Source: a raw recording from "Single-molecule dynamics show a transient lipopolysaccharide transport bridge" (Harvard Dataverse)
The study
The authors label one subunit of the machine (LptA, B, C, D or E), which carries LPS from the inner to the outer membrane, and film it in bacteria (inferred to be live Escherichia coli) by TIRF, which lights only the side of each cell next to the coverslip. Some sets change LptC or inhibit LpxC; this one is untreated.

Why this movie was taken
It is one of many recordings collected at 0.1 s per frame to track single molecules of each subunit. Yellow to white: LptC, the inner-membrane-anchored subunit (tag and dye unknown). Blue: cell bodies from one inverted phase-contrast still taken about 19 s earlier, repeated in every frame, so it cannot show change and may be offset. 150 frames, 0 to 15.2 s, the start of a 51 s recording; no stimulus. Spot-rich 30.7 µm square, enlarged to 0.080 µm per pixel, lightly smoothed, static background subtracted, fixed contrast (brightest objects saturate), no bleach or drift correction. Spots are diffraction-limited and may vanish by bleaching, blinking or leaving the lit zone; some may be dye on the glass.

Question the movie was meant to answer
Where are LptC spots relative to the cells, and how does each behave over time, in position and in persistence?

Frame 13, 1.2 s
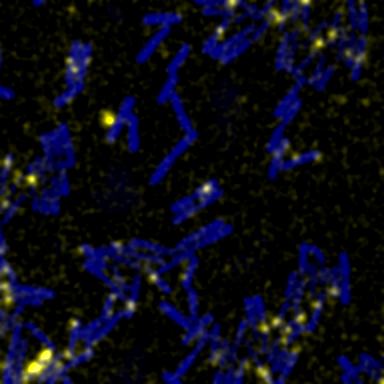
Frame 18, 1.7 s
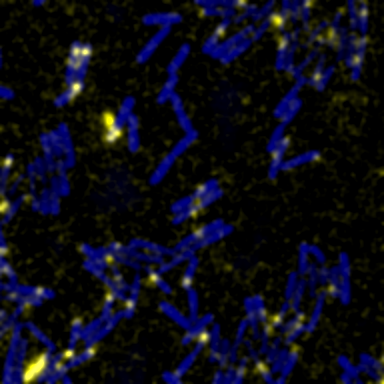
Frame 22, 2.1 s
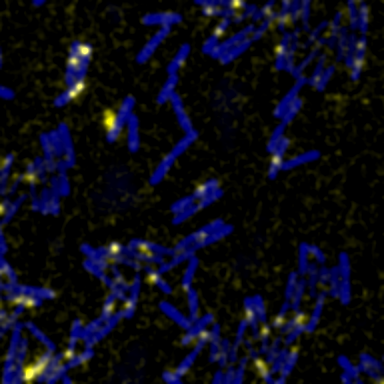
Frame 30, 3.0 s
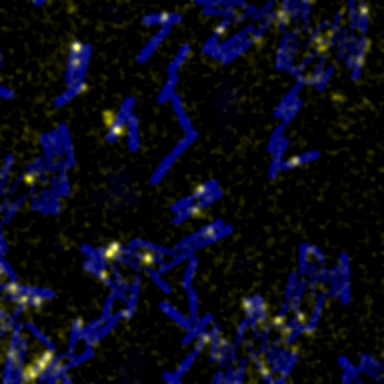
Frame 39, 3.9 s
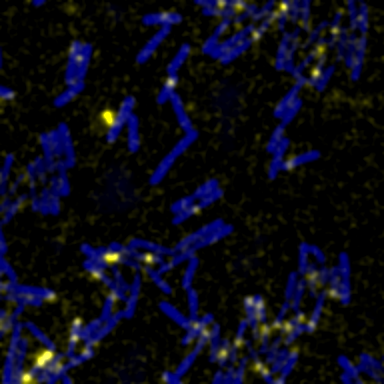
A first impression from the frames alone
One rod-junction site is lit by LptC in at least three separate episodes. Seen: a spot lies at this junction at about 1.2-2.6 s, again through most sampled frames from 4.6 to 8.2 s, and again at about 11.2-12.1 s. By eye the positions agree within a few tenths of a micrometre, some within about 0.1 µm. Between episodes the site is weak or dark. Known: LptD and LptE in the outer membrane move very little, so a fixed partner could capture successive LptC molecules. Inference: this could be a reused bridge site. One blinking restrained dye, dye on the glass, or closer contact with the coverslip at the junction would look the same. The notes describe single stays here but not the long-term recurrence.

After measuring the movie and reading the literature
One cell junction lit repeatedly, at shifting positions
Spots of a lipopolysaccharide-transport protein reappear near one place where bacteria touch, but at shifting positions, and 11 of 37 similarly busy places in the same movie are relit as often, so this is not evidence of a reused docking site.

What could not be tested comes first: no outer-membrane marker, fixed cells, dye control or full 51 s recording was available, so no cause is proved. The test I could run on the reuse idea came out against it at this junction.

LptC is anchored in the inner membrane and reaches the outer membrane when a transport bridge forms. If outer-membrane partners stay put, successive LptC molecules might stop at one point, and the first reader proposed such a point where rods meet.

Spots do come and go there: within 0.24 um of the site they are detected in 37 of 150 frames, around frames 1-11, 15-29, 44-54 and 121-126. The listed times are partly wrong. The place is lit at the start, is dark from about 6 to 12 s apart from one faint detection, and some listed spots are neighbours.

The episodes do not share one point. The four main centres are 0.05 to 0.35 um apart, and spots wander within episodes, whereas a fixed spot elsewhere holds to 23 nm and bulk drift is at most 0.4 pixel. Only first and last nearly coincide, and the last is itself spread out. Several spots light around the junction at once.

Nor is the recurrence rare. Of 37 separate, similarly busy sites, 11 have at least three visits. No pair of quasi-static stays here repeats within 0.1 um after 2 s, and all local stays together cluster no more than chance.

Some measurements go the other way. The four named episodes alone are tighter than random local positions (p 0.005-0.073), although they were selected for closeness. The main movie also has a small revisit excess (60 against 46, p=0.02; 0.02-0.056 over null settings). In the two other LptC movies the same test is not significant (p=0.58, 0.23), though one has more short-gap returns. LptE gives a strong excess, 90 against 40, as slow molecules lost and re-detected should. The test finds reuse in 10% of stays 98% of the time, but in 5% only 45% of the time; rare reuse is not excluded.

The best explanation, inferred rather than shown, is independent or sliding LptC pausing in a crowded patch, perhaps helped by overlapping envelopes or closer glass contact. Sparse stills, smoothing and projection can merge such pauses into one apparent site.

The source paper could not be opened. The nearest paper opened argues that LptD docking points are widespread and not limiting. Nothing new is established here.

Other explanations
1. One blinking, weakly restrained molecule or small cluster, about 10%. For: short gaps (frames 11-14, 25-28). Against: displacements and about 6 s dark. 2. Glass-bound dye, about 2%. Against: moves more than the fixed reference spot. 3. Closer coverslip contact or overlapping envelopes raising local detection, about 7% as the main cause, and a likely contributor; no axial information to test it. 4. Reused outer-membrane docking point, about 6%. For: the items under AGAINST above. Against: off-point episodes and no significant replication in 2 of 2 LptC movies. Power is limited: on randomised data, true returns in 2%, 5% and 10% of stays are detected 15%, 45% and 98% of the time, so reuse in 5% of stays or fewer would often be missed.

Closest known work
Nearest opened: PMC11898776 (by keyword). It says single-molecule experiments detected bridge formation in E. coli, LptD is present around the cell periphery including where no LPS is transported, and docking points do not appear limiting. Same question (where bridges form); differs in following bulk LPS over generations, not molecular revisits. What is left as new: nothing established; per-site reuse is neither shown there nor here. PMC10842706 (source; tried, not openable). PMC12498426 (opened by keyword): LptC dynamics in vitro, no cellular positions. PMC13742822 (opened by keyword, no match): structural docking. PMC8727689 (not opened, search abstract only): Lpt complex stability.

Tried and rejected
Other possible location near (153,277): fixed spot frames 1-29, then one at (148.5,272.9) frames 64-82, ~0.5 um apart. Drift: too small. Two saturated blobs removed: movie-wide excess stays (49 vs 33.9-36.6, p 0.013-0.037), so they do not cause it, but no tight pair lies at this junction. My first power check added 5% returns to data that already had an excess (60 to 73) and flattered the test; repeated on randomised data, power at 5% is only 45%. My first site comparison used overlapping pixels (53%); with separate sites it is 30%. Processing: sampled stills omit most frames, and smoothing, 2x enlargement and 2D projection blur neighbouring positions on overlapping cells; these can make separate pauses look like one site, though they do not create the spots.

